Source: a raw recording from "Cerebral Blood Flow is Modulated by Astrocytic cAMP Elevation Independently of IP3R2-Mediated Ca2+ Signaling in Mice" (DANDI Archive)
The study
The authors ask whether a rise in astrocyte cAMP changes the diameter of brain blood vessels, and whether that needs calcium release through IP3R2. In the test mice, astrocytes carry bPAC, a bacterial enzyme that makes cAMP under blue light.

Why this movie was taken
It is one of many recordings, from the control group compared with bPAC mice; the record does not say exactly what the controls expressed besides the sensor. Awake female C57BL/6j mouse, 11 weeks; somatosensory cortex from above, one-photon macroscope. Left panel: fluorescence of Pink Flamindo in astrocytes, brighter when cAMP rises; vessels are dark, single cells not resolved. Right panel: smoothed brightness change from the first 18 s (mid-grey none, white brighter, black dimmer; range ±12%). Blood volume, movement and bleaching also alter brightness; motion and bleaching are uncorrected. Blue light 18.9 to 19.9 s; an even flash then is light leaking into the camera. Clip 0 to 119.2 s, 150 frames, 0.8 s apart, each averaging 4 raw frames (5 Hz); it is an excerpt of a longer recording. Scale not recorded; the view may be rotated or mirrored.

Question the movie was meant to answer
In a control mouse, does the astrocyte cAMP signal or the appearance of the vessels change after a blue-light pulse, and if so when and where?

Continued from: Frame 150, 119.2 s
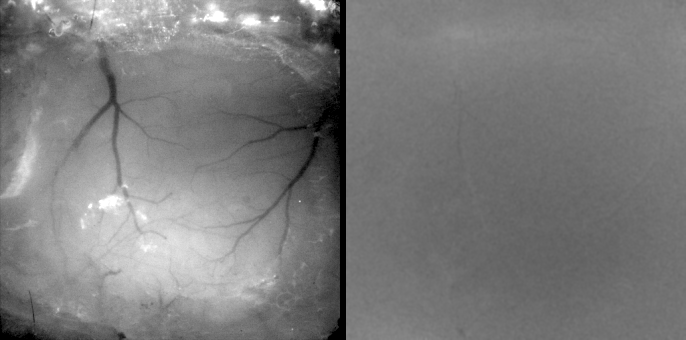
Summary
Cortical astrocytes sit between neurons and vessels. Receptor-driven synthesis and phosphodiesterase breakdown set their cAMP, while smooth muscle sets arteriole calibre. Here Pink Flamindo reported pooled astrocyte cAMP, and blood absorption made the vessels dark.

Before the light, tissue and vessels already fluctuated; the tissue rose about 2% at 4.0 s and sat about 1% below baseline just before the pulse. At 19.2 s leaked blue light swamped the sensor. A residue at 20.0 s shrank to about 1% in the brightest tissue by 20.8 s and was gone by 21.6 s, too fast for usual cAMP clearance. The tissue then swung between about 2% below and 1.5% above baseline, with no distinct astrocyte patch.

Both vessel trees paled and recovered about every 4 s, first clearly after the pulse at 28.8 s, strongly at 34.4 and 45.6 s, for a longer spell at 70.4 to 79.2 s and again at 96 to 107 s. They darkened at 48.8 s and, mainly in the left tree, at 108.8 to 109.6 s. At the main palings the trunks kept their width to about 2% and their position, so constriction and defocus are poor explanations; changed blood content or oxygenation fits better. The one clear brain movement came at 100.8 to 101.6 s.

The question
Astrocytes: no detectable sustained cAMP rise. After 21.6 s the signal held its pre-pulse level, and later swings were small, brief or field-wide. For comparison, a bPAC recording from this dataset with the same pulse length rose about 15% and took roughly 80 s to decline, so a response of that kind would have been obvious. A rise of a percent or two could still be hidden, and cAMP during the pulse was unreadable (19.2 s).

Vessels: their appearance did change, mainly from 28.0 s, but the first paling matched one seen before the light at 3.2 s. The trunks then averaged slightly paler than before the pulse, with stronger swings. A second control recording of this animal and two other awake controls showed no comparable sustained paling, so a spontaneous change is more likely than a response to light. One pulse cannot exclude a small early effect. Near-resting frames at 64.0, 80.8 and 119.2 s show no lasting change.

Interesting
1. The vessels' paling and the tissue's brightening are only partly in step: the tissue follows the left trunk within about 0.8 s on average, and vessels pale while the tissue stays below baseline (38.4, 84.8 s). Blood absorption may change first in surface vessels and then in the tissue. I am fairly sure of the mismatch and moderately sure it is vascular, because the trunk's width and position hardly change. Two-wavelength haemoglobin imaging and faster sampling, with breathing recorded, would test it.

2. The left tree often seemed to pale before the right, but the two rise and fall together with no delay of a whole frame; the left simply changes about twice as much in its trunk. My confidence in a biological delay is low. Identifying vessel type by flow direction, then cross-correlating faster recordings, would test it.

3. Late dimming was strongest between and below the trees (110 to 119.2 s), about 1.5% on average, while tissue at the left margin stayed near baseline. Bleaching, more blood or slightly lower astrocyte cAMP could cause it. I am fairly sure of the pattern but not of its cause. Haemoglobin-corrected imaging, recordings without the pulse and a binding-dead sensor would separate these.

